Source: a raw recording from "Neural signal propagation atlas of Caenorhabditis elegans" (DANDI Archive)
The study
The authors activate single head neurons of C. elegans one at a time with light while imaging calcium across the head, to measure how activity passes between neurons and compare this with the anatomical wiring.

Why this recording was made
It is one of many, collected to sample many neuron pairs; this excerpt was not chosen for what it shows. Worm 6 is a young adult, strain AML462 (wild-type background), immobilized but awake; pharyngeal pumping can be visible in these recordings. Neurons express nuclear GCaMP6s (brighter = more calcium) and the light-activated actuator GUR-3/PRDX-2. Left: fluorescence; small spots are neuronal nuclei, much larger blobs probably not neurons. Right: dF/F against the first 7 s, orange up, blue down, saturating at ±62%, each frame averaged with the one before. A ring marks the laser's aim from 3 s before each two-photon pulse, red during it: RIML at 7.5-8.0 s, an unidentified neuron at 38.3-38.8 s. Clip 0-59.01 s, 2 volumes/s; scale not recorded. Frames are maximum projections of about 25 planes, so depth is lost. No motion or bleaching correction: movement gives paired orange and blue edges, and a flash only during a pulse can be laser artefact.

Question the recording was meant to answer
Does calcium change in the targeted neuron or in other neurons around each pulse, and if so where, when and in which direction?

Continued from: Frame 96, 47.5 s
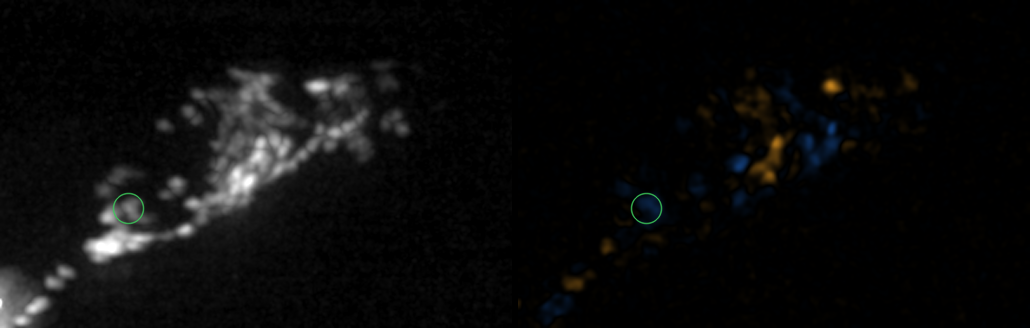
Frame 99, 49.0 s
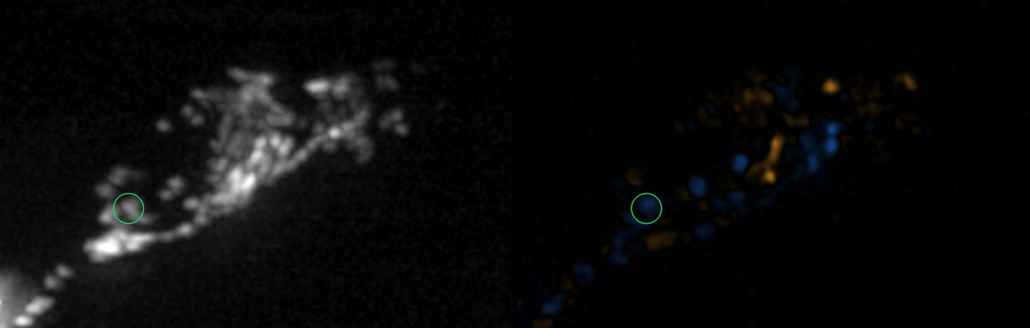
The anterior dorsal neuron keeps losing calcium, but more slowly. Its signal eases from about 65% to 55% above baseline between 47.5 and 49.0 s, so a little influx probably still offsets clearance, or the last stage of clearance is simply slow.

The second target holds about 20-25% above its pre-pulse level, still below its opening brightness, more than 10 s after its pulse. The isolated nucleus between it and the head ganglia sinks again from 48.5 s. Slow spontaneous activity or a small displacement could explain both as well as any effect of the pulse, and displacement is plausible because the posterior ventral cluster gains signal along its anterior side while nearby cord nuclei change from gain to loss.

RIML is only about 30% above baseline at its aim. The two peaks that persist in its cluster are not RIML's own: one lies dorsal-anterior to it, the other just ventral, and the ventral one is now the stronger. This fits neighbouring cells holding or gaining calcium after RIML has largely cleared, although slight movement could add to the ventral gain. A few nuclei anterior to RIML dip more distinctly, continuing a slow decline too gradual to tie to either pulse.

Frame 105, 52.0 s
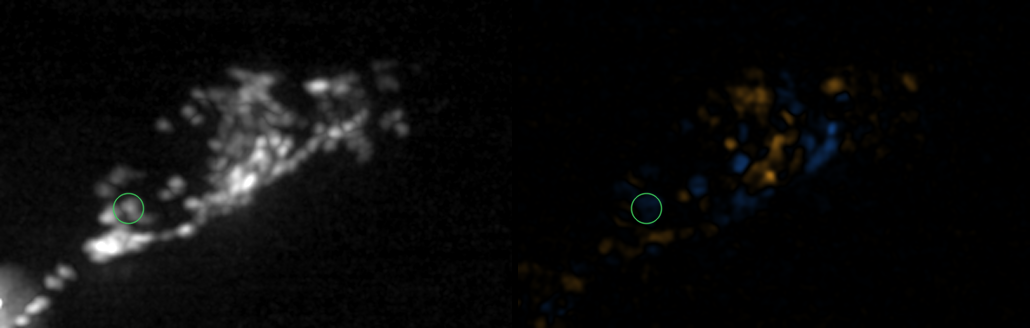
A small nucleus at the posterior edge of the head ganglia, dorsal and posterior to RIML, gains calcium with no new stimulus. It is near baseline at 49.5 s, clear by 50.5 s and still about 60% up at 52.0 s, and it also brightens in fluorescence. Its compact, unpaired rise begins before the later shift, so calcium entry is likelier than movement. It lies where a nucleus rose at 9.5 s and again near 20.5 s, so it is probably the same cell firing in repeated bouts, which weakens the case that the first was evoked by RIML.

The second target eases upward from about 51.0 s, to about 40% above its pre-pulse level though still below its opening brightness. This comes too late and too gradually to assign to the pulse. RIML's own nucleus is down to about 25% above baseline, while the nuclei ventral and dorsal-anterior to it stay higher, and the anterior dorsal neuron fades a little further.

At 52.0 s ventral cord nuclei abruptly reverse from loss to gain, so the tissue probably shifts slightly. The broader patch around RIML and the stronger dorsal patch then cannot be read as recruitment.

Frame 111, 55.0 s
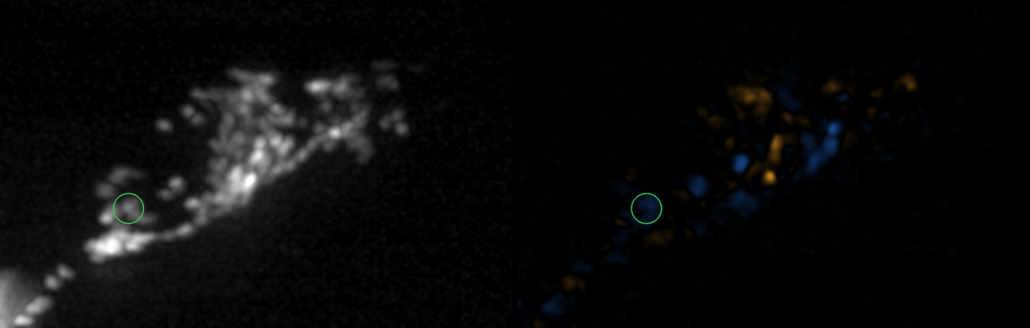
RIML returns almost to baseline about 47 s after its pulse. The nucleus at its aim falls from about 25% at 52-53 s to below 10% by 55.0 s, so its response lasted tens of seconds but did end. The signal still seen around it belongs to other cells: an elongated dorsal-anterior peak and a compact one just ventral to RIML, which has brightened steadily and is now the strongest. Slow recruitment or spontaneous activity could drive that ventral cell, with some help from a small dorsal shift of the tissue.

The small nucleus at the posterior edge of the head ganglia winds down: about 60% up at 53.0 s, it fades to about 30% by 54.0-55.0 s. A few seconds of calcium entry followed by clearance fits a brief spontaneous or network-driven burst. The anterior dorsal neuron has also nearly finished clearing calcium, with about a quarter of its former rise left.

The second target stays below its opening brightness but above its pre-pulse level, without a clear response shape. The isolated nucleus between it and the ganglia sinks again. Ventral cord nuclei keep switching between gain and loss, favouring repeated small movements over signalling.

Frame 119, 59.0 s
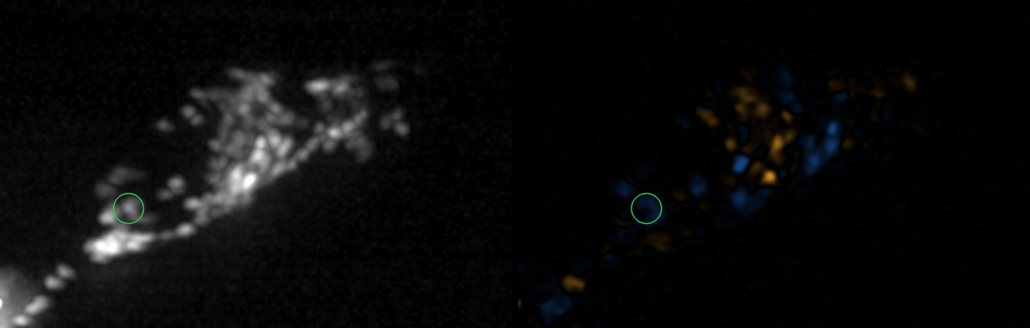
RIML is back at baseline 51 s after its pulse, within about 5-10% of its starting level. The raised calcium left around it is in neighbours: the nucleus just ventral to it, about 60-80% up and the strongest in the cluster, and the two dorsal-anterior nuclei, about 30% and 50% up. Their persistence after RIML has cleared suggests activity of their own rather than continued drive from RIML, though a small dorsal shift may add to the ventral gain.

The small neuron dorsal and posterior to RIML gains calcium again, from about 55.5 s to a peak near 70% at 57.0 s, easing from 58 s. The restart coincides with a one-volume twitch that displaces the isolated nucleus at 55.5 s. Repeated rises without a new pulse favour spontaneous or network-driven bursts, further weakening the case that its first rise was propagation from RIML.

The nucleus just posterior to RIML is about 45% low, the end of a slow decline through the whole clip, so inhibition is possible but unproven. The second target ends about 20% below its opening level yet about 30% above its pre-pulse level. That rise is too gradual to separate an evoked response from spontaneous recovery. With one pulse per target, RIML's response is convincing; propagation is not.

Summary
Head neurons depolarize, calcium enters, and nuclear GCaMP6s reports it with a delay. GUR-3/PRDX-2 lets light depolarize a chosen cell. Most neurons stayed near baseline until RIML's pulse (7.5-8.0 s). The nucleus at the aim flashed in the pulse volume, rose steadily from about 11 s, peaked near 17 s at more than twice its baseline, held near double until about 33 s, then declined to baseline by about 55 s. Neighbours had their own time courses: a dorsal-anterior nucleus was raised from 8.5 s, a small dorsal-posterior one from 9.5 s, a dorsal one from 9.5-10.5 s that faded by 25 s, a second dorsal-anterior one that climbed from about 15 to 22 s and stayed up, and one just ventral that brightened from about 36 s to the end. An anterior dorsal neuron switched on unprompted near 32-33 s, began declining around 45.5 s and was mostly cleared by 55 s. The second target declined by about 40% before its pulse (38.3-38.8 s), flashed during it, then averaged about 15-20% above its pre-pulse level for several seconds. Brief local movements at 20.0 and 55.5 s, and slow small drift, complicate weaker changes.

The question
This movie answers partly. Calcium rose in RIML after its pulse and stayed high for about 25 s before clearing. Overlapping nuclei leave some doubt about which cell is RIML, because the earliest lasting rise (8.5-9.0 s) lies at the dorsal-anterior side of the aim. The second target gave at most a weak response: most of its flash was laser light, which also lifted the background, and the small excess that followed was the largest step among more than 60 nuclei but could be spontaneous recovery. It never exceeded its level at the start of the clip for long. Near RIML, the early rises dorsal and dorsal-anterior to it are candidates for propagation, but direct light on close neighbours is possible and one pulse proves nothing. The dorsal-posterior nucleus rose again near 20.5, 50 and 55.5 s without a pulse, so its first rise may be spontaneous. The nucleus just posterior to RIML fell gradually through the clip, without a step at the pulse.

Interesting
1. RIML's calcium far outlasts its 0.5 s pulse. Lingering GUR-3/PRDX-2 signalling or recurrent excitation could sustain it; in another recording of this dataset a different target, URXL, also stayed raised about 20 s after its pulse, so the actuator may be enough. I am confident of the persistence and of its end, not of the cause. Repeated pulses with depth-resolved imaging, in wild type and in *unc-13* or gap-junction mutants, would help separate these.

2. The active cells around RIML change over time: as RIML and its dorsal neighbour clear, a dorsal-anterior nucleus stays up and a ventral one gains. This could be delayed spread through RIM's gap-junction partners, which include AIB, AVA and AVE (PMC8570696), or unrelated spontaneous states. I am fairly confident that the time courses differ, but cannot name the cells. NeuroPAL identification and recordings without pulses would test it.

3. Several nuclei, just posterior and anterior to RIML, lose 40-50% of their signal by the end. Tyramine from RIM can inhibit targets through the chloride channel LGC-55 (PMC4562599), but the slow declines fit drift or spontaneous change as well, so confidence is low. Repeated RIML pulses in *tdc-1* and *lgc-55* mutants, with motion correction, would test this.

